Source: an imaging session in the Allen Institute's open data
# A motor cortex neuron that stayed quiet until its reward was near

A thirsty mouse was given control of a water port through one neuron in its motor cortex. When the neuron brightened, the port stepped toward the mouth. The mouse earned water on each of the first 28 trials, which looks like mastery. It then began to miss, and it failed all of the last six.

The cells suggest that the loop ran partly backwards. The port crept forward while the neuron was quiet. When the port came close, the neuron fired and usually pulled it the rest of the way. It fired harder still as the mouse drank, along with half of the active cells around it. That large group had already been firing together before the task began. When the port's free ride slowed, the neuron did not take over.

## The circuit and the experiment

Layer 2/3 of motor cortex receives input from sensory cortex and thalamus and passes activity to the deeper layers that command movement. Its excitatory cells contact each other and share local inhibitory neurons. A brain-computer interface asks whether an animal can find and drive one chosen cell in this network, the conditioned neuron. In published work with this task, mice do so within tens of trials. The conditioned neuron's response roughly doubles by trial 40, while most other cells change little (Daie et al., 2026, bioRxiv preprint).

This session comes from one nine-month-old male mouse. Its labelled neurons carried both a calcium indicator, XCaMP-G, and a light-gated channel, ChRmine, so they could be watched and also made to fire. They are presumably mostly pyramidal cells, but the records give neither the cell type nor the mouse's earlier training. The imaged field lay 120 µm deep in primary motor cortex, was about 0.8 mm wide, and held 355 detectably active cells. Percent changes below refer to fluorescence, an indirect measure of firing.

Each trial began with the port withdrawing and a tone sounding. The port then had 10 seconds to make 13 steps, after which a lick released water. After a reward, the next trial waited until the neuron's signal had subsided. Following a brief false start, the mouse completed 46 trials in eight minutes and was rewarded on 37. Seven minutes of rest preceded the task. At the start and end of the session, light was aimed at 90 cells, one at a time, about every 0.6 s.

## 1. The conditioned neuron fired hardest after its job was done

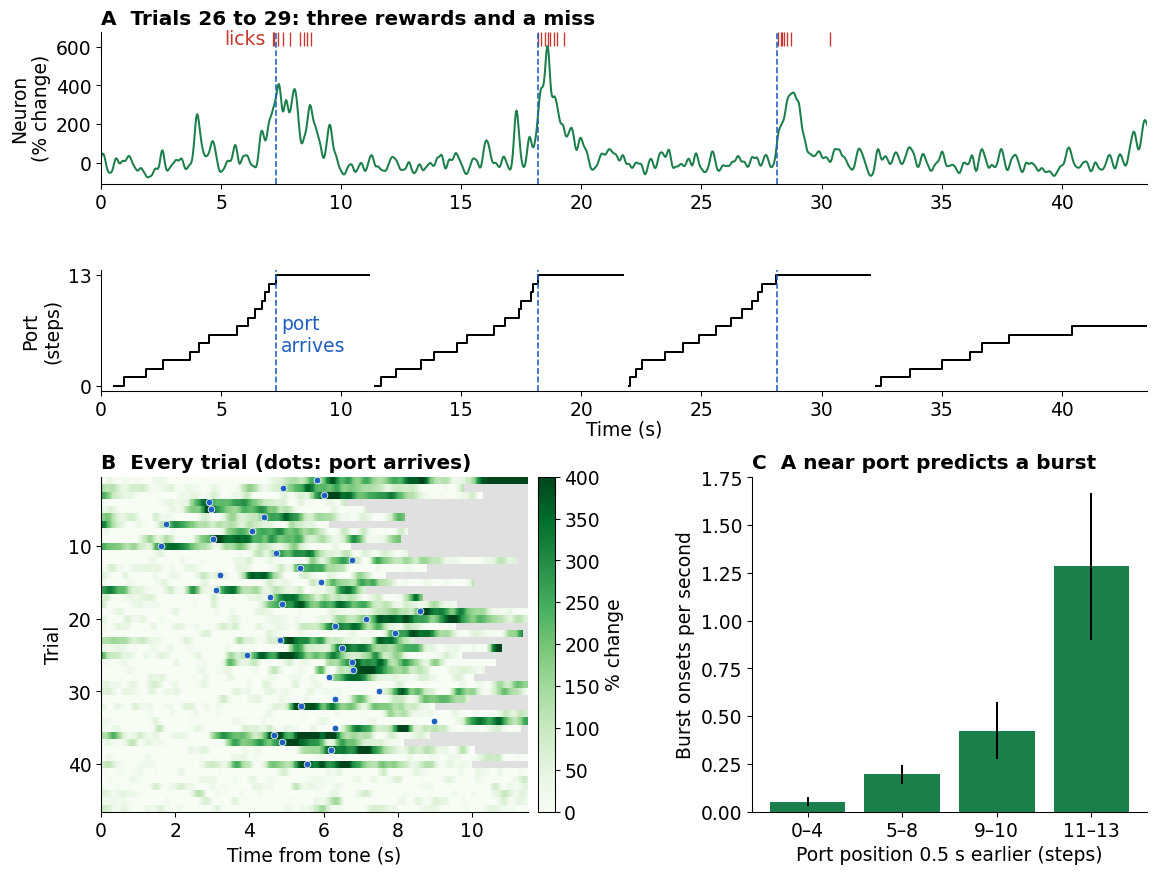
On a typical trial the neuron stayed quiet for several seconds after the tone. Its first burst, meaning at least a doubling of fluorescence for 0.2 s, began a median of 0.56 s before the port arrived. It averaged 101% above baseline in the last second before arrival and 264% in the first second afterwards. The later second was the stronger on 36 of 37 rewarded trials, and the peak came a median of 0.5 s after arrival. Of all the signal it produced above baseline, 79% fell in the third of the time between arrival and the next trial, when it could no longer earn anything. Calcium signals outlast spikes, and allowing for this cell's decay leaves the later second only about 1.5 times as strong as the earlier.

The neuron followed the tongue, but loosely. On six trials the mouse licked late, and the neuron stood at only 31% at arrival, rising when the lick came. On 20 trials the mouse reached out and touched the port before it arrived. On the 11 earliest of these, the neuron was only about 100% above baseline at first contact and peaked 1.3 s later, half a second after water came. Its burst began before the first tongue contact on 32 of 37 trials, with a median lead of 0.43 s across rewarded trials.

Water therefore cannot be what starts the burst, though drinking may strengthen it. The neuron probably takes part in the movement to the port. Whether it relates to tongue, jaw, forelimb or posture is unknown, because only tongue contacts were available, and licks that fell short of the port went unseen.

## 2. The port moved without the neuron, and a near port predicted its burst

The neuron did have power over the port, which made 5.2 steps per second while the cell was bursting. But the port also made 1.4 steps per second while the cell was quiet, meaning less than 50% above baseline. The control signal was dim and flickered almost randomly from one image to the next, crossing the movement threshold in 17% of quiet images. It also gave equal weight to a touching neighbour that was not excited at licking, although its large swings came mostly from the conditioned neuron.

On rewarded trials, 57% of all steps, and 70% of the first eight, were made while the conditioned neuron was quiet. Undetected single spikes may account for some of these. Only about four of the 13 steps came in the final second, whereas in the published sessions most of the travel happens then.

This creeping suggests what sets the neuron off. With the port within four steps of its start, first bursts began at a rate of 0.05 per second. The rate was 0.20 at five to eight steps, 0.42 at nine or ten, and 1.3 at eleven or more (panel C above). Eight bursts in that last group began only after arrival, and up to arrival the rise was about tenfold. Port position predicted a burst even after allowing for time since the tone (p < 0.00001). Time added nothing once position was known (p = 0.7).

There is a risk of circularity, since a neuron that is warming up also pulls the port closer. The relation survived, more weakly, when only steps made during quiet counted and the cell's own recent activity was allowed for (p = 0.01).

The likely mechanism is a feedback loop through the body. In the published task, a pole on the port lets the mouse feel its approach with the whiskers. The mouse would then prepare to lick, the neuron would fire as part of that act, and the burst would pull the port through its last few steps. Such a loop can deliver water without the animal ever singling out the cell.

## 3. When the free steps dwindled, the neuron did not compensate

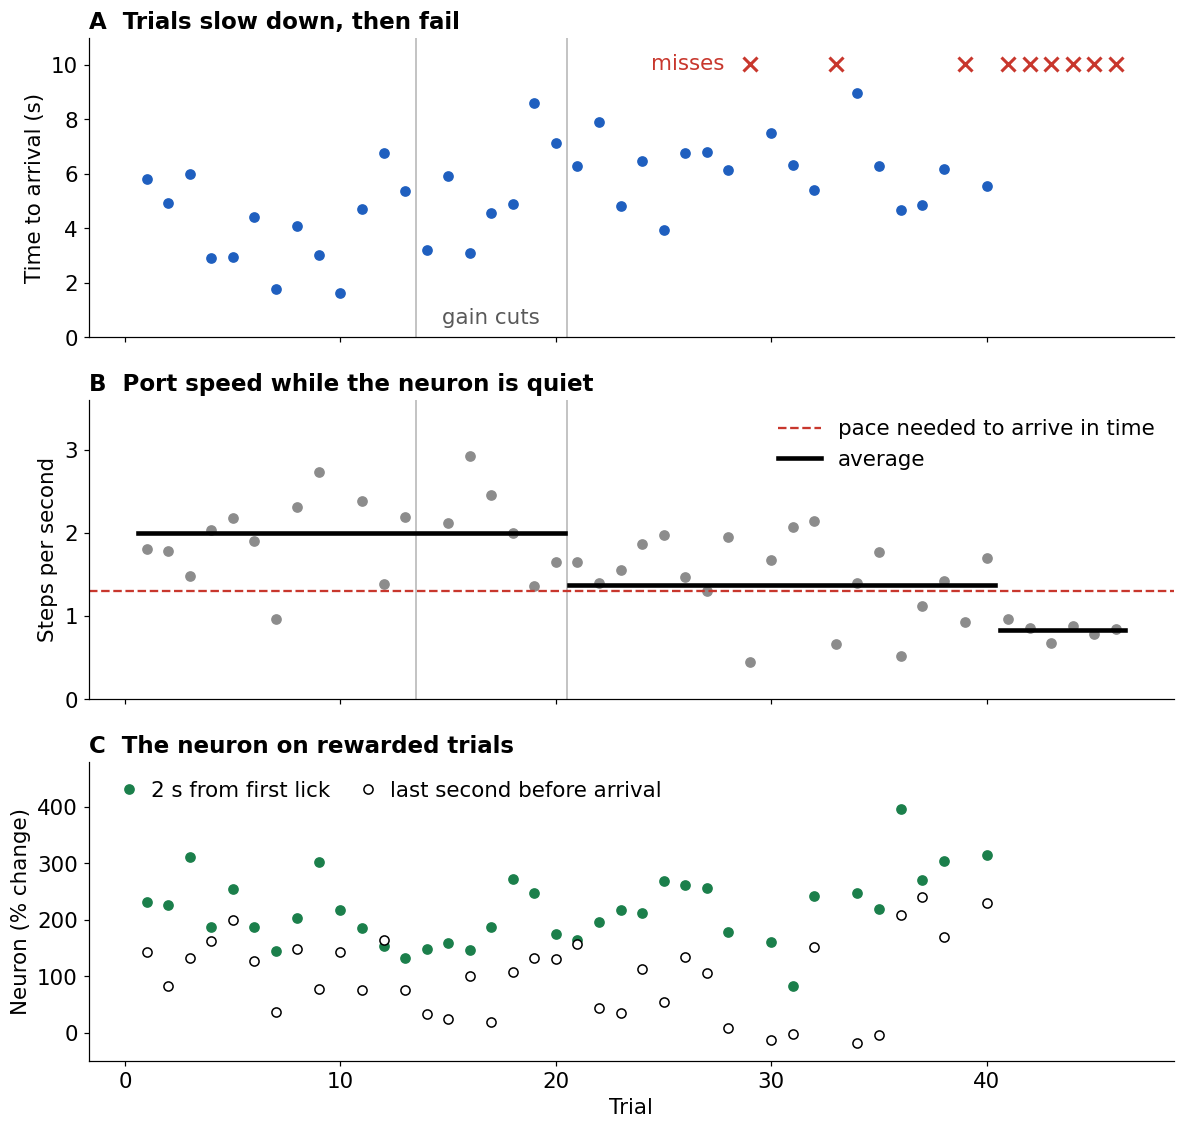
The gain between fluorescence and port speed was cut twice, at trials 14 and 21, by 39% in all. Median time to arrival rose from 4.6 s in the first 20 trials to 6.3 s on later rewarded trials.

Arriving in time required 1.3 steps per second. While the neuron was quiet, the port made 2.0 steps per second in trials 1 to 20, enough to win with no bursts at all. It made 1.4 in trials 21 to 40, and 0.8 in the last six. That last fall coincided with an image shift of a micrometre or two and a dimming of the touching neighbour, so it may have been optical. All nine misses ended with the port between 7 and 11 steps out of 13.

Across rewarded trials, the neuron's activity in the second before arrival showed no trend (rank correlation −0.05). Its response during licking was full-sized on the first trial and rose only from 204% in the first 20 trials to 235% afterwards, which is within chance.

Two observations hint at the beginnings of learning. The neuron held its licking response while that of the typical lick-excited cell faded by a quarter, though nearly a third of those cells held theirs too. And the last four rewarded trials included its three strongest pre-arrival responses of the session. The surrounding cells were also unusually active before arrival on the last two of those trials, so the mouse may simply have started moving earlier. Six failures followed.

A slow port may not fully explain those failures. Depending on how a burst is counted, the neuron produced two or three in the last six trials, where the port's position predicted six to eight. After 37 rewards the mouse may have been losing interest. Weaker help from the apparatus and weaker motivation cannot be separated here.

## 4. Half the active cells fired around licking, by varying amounts

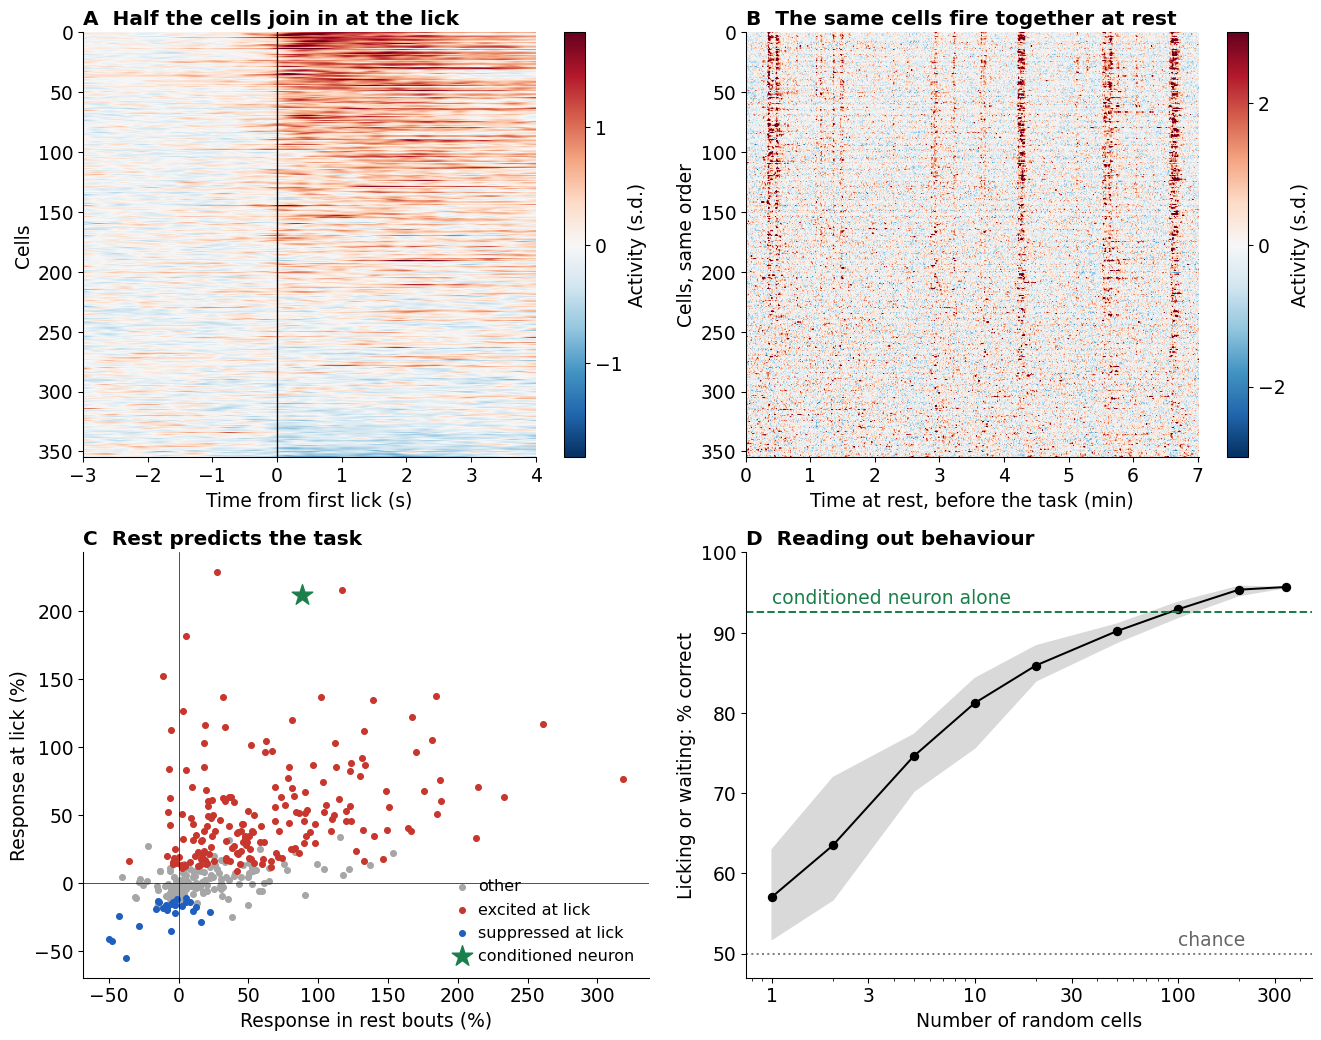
In the two seconds after the first lick, 186 of the 355 cells (52%) were more active than while the mouse waited, and 26 (7%) were less active. The median excited cell brightened by 43%. Only 12 cells, the conditioned neuron among them, were reliably excited in the second before contact. The median excited cell reached half its peak within about 0.1 s of contact, and most peaks fell between 0.15 and 2.2 s. This ensemble mainly accompanies and follows the action.

Licking shook the brain slightly, but shaking does not explain the response. In images with no sideways displacement, the excited cells kept 96% of their response. Removing everything that image motion could account for still left 145 excited cells, and fully subtracting the glow of surrounding tissue left 183. The 90 cells chosen for light stimulation before the task gave the same share, 47 of 90.

Large calcium events, which in these dim cells meant more than a doubling of fluorescence, were sparse. The median cell produced 2.7 per minute, each lasting about 0.6 s. At a given instant, 2.4% of cells were in such an event during waiting and 8.7% during licking. A typical excited cell had one on only 30% of rewards, and each reward brought them in between 40 and 116 cells. The conditioned neuron had one every time.

Beneath these peaks, much the same cells took part in each reward. A typical excited cell rose above its waiting level on about 80% of rewards, where chance is 50%. Even on rewards without a large event it brightened by 17%. The pattern fits a widely shared input that raises many cells each time and drives a changing few of them hard.

With signals this noisy, an observer needs many ordinary cells to tell licking from waiting. Given half a second of activity from trials not used for training, one random cell was right 57% of the time, where chance is 50%. Ten cells reached 81%, fifty reached 90%, and the whole population reached 96%. The conditioned neuron alone scored 93%, as well as about a hundred random cells. It was one of the brightest signals in the field, and its bursts helped to time the licks, so it had advantages.

## 5. Few cells marked the start of a trial, and over a third marked nothing

Only about 20 cells (6%) responded at the start of a trial, and two thirds of them also fired at licking. Their response reached half its size about 0.15 s after the port began to withdraw, slightly before the tone, and was nearly over within a second. The sound or touch of the retreating port is the likely trigger.

The conditioned neuron was not among them, so the event that opened each trial gave it no push. Trial-start cells responded as strongly in the six final failures as earlier, which means the circuit was still registering each new trial after the mouse had stopped succeeding.

Another 136 cells (38%) had no reliable response to trial start, approach or licking. They still produced a median of 1.9 large events per minute. Pooled, they told licking from waiting 63% of the time, so some are weakly tuned. Others may serve movements that this task did not call for. Completely silent cells are missing from this count.

## 6. The ensemble existed before the task

During the earlier rest, with no trials running, the population broke into six large bouts of shared activity. These lasted 1 to 9 s and filled 7% of the time (panels B and C of the figure above). They recruited 139 of the 186 cells that would later be excited at licking, against 46 of the 136 unresponsive cells and only one of the 26 that would be suppressed.

A cell's response in these bouts predicted its later response at the lick (rank correlation 0.61). Pairs of cells that fluctuated together at rest also did so in the task (correlation across pairs 0.59). The conditioned neuron's best-matched partner, 84 µm away, had a correlation with it of 0.61 at rest and 0.67 in the task. The ensemble also flared on three of the nine misses, two of them among the last six, with no tongue contact and no water.

Most of these cells are therefore not specifically reporting reward. The best guess is that the resting bouts were fidgeting, grooming or surges of arousal, and that drinking engages much of the same circuitry. Movement-related activity is known to be widespread in the mouse brain and stronger in motor regions (Wang et al., 2025, Nature Neuroscience).

The match was not complete. The typical excited cell responded about equally in resting bouts and at the lick, but the conditioned neuron on average preferred the lick, at 212% against 88%. It fired strongly in three bouts and barely joined the others. It may be tied to a particular movement that only some bouts contained.

## 7. Light aimed at one cell dimmed its neighbours

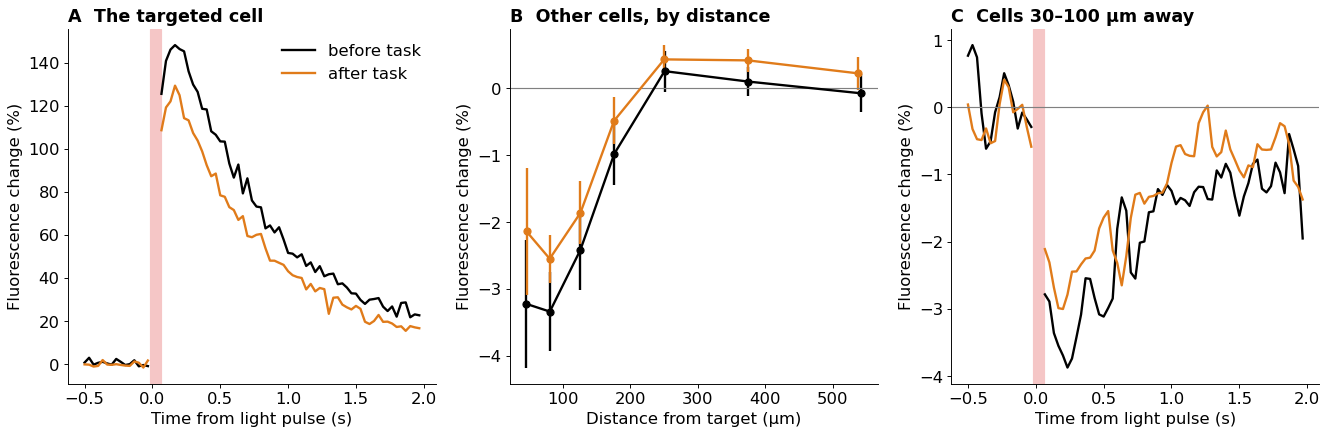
Cells that fire together might do so because they excite each other. Light stimulation tested this. A brief pulse more than doubled the fluorescence of a well-driven target cell, and the signal fell by half in about 0.6 s.

Cells 30 to 100 µm from the target became dimmer, by 3.3% before the task and 2.4% after it, relative to their average response to all targets. The dip was mostly in place within 0.1 s of the pulse, was deepest at about 0.2 s, and faded over a second or more. It appeared around 41 of 50 testable targets before the task and 52 of 63 afterwards, and it was far larger than chance arrangements of the targets gave (p < 0.001 each time). It was gone by about 200 µm. For pairs measured both times, it did not change detectably across the task (p = 0.35).

Strong, repeatable excitation appeared only within about 30 µm, where stray light could have driven the neighbour directly. Among 3,910 pairs more than 60 µm apart, one showed apparent excitation both times, no more than chance. Members of the licking ensemble did not, on average, excite other members at those distances, and nearby members dimmed like other cells. With about 20 pulses per target in each round, weak individual connections would have been missed.

A narrow excitatory centre with a suppressive surround is known from auditory and parietal cortex (Khoury et al., 2025, Journal of Neuroscience). The usual explanation is that the driven cell recruits inhibitory interneurons, which quieten the cells around it. Here, unexpectedly, the dip did not grow with the target's response in either round. After the task, the weakest third of targets brightened by 35% and the strongest third by 144%, yet their neighbours dimmed equally. Rarely active neighbours dimmed about as much as busy ones. The dip could be inhibition that saturates easily or is recruited by other cells in the beam. It could also be a direct effect of the light on the tissue, since no pulses were aimed at empty sites for comparison.

Either way, single targets showed no sign of spreading excitation across the field. Correlations during the task were weakly positive and almost independent of distance, averaging 0.053 for cells 30 to 60 µm apart and 0.045 for cells more than 500 µm apart. The ensemble is therefore more likely to be raised by input shared across the field than ignited by any one member. Excitation that needs many cells acting together remains possible.

## What this session suggests

The measurements show a conditioned neuron that belonged to a pre-existing ensemble, fired mostly around licking, and was most likely to burst once the port was already near. They give no firm evidence that it learned.

Any explanation is a guess. For the first 20 trials, water would probably have come without a single burst, so there was little to teach the cell. When it did fire, dozens of other cells fired too, so reward could hardly point to this one. Eight minutes in one mouse cannot show whether longer practice would have succeeded. They do show that a perfect run of rewards can occur with a neuron that stays quiet for much of the port's journey.

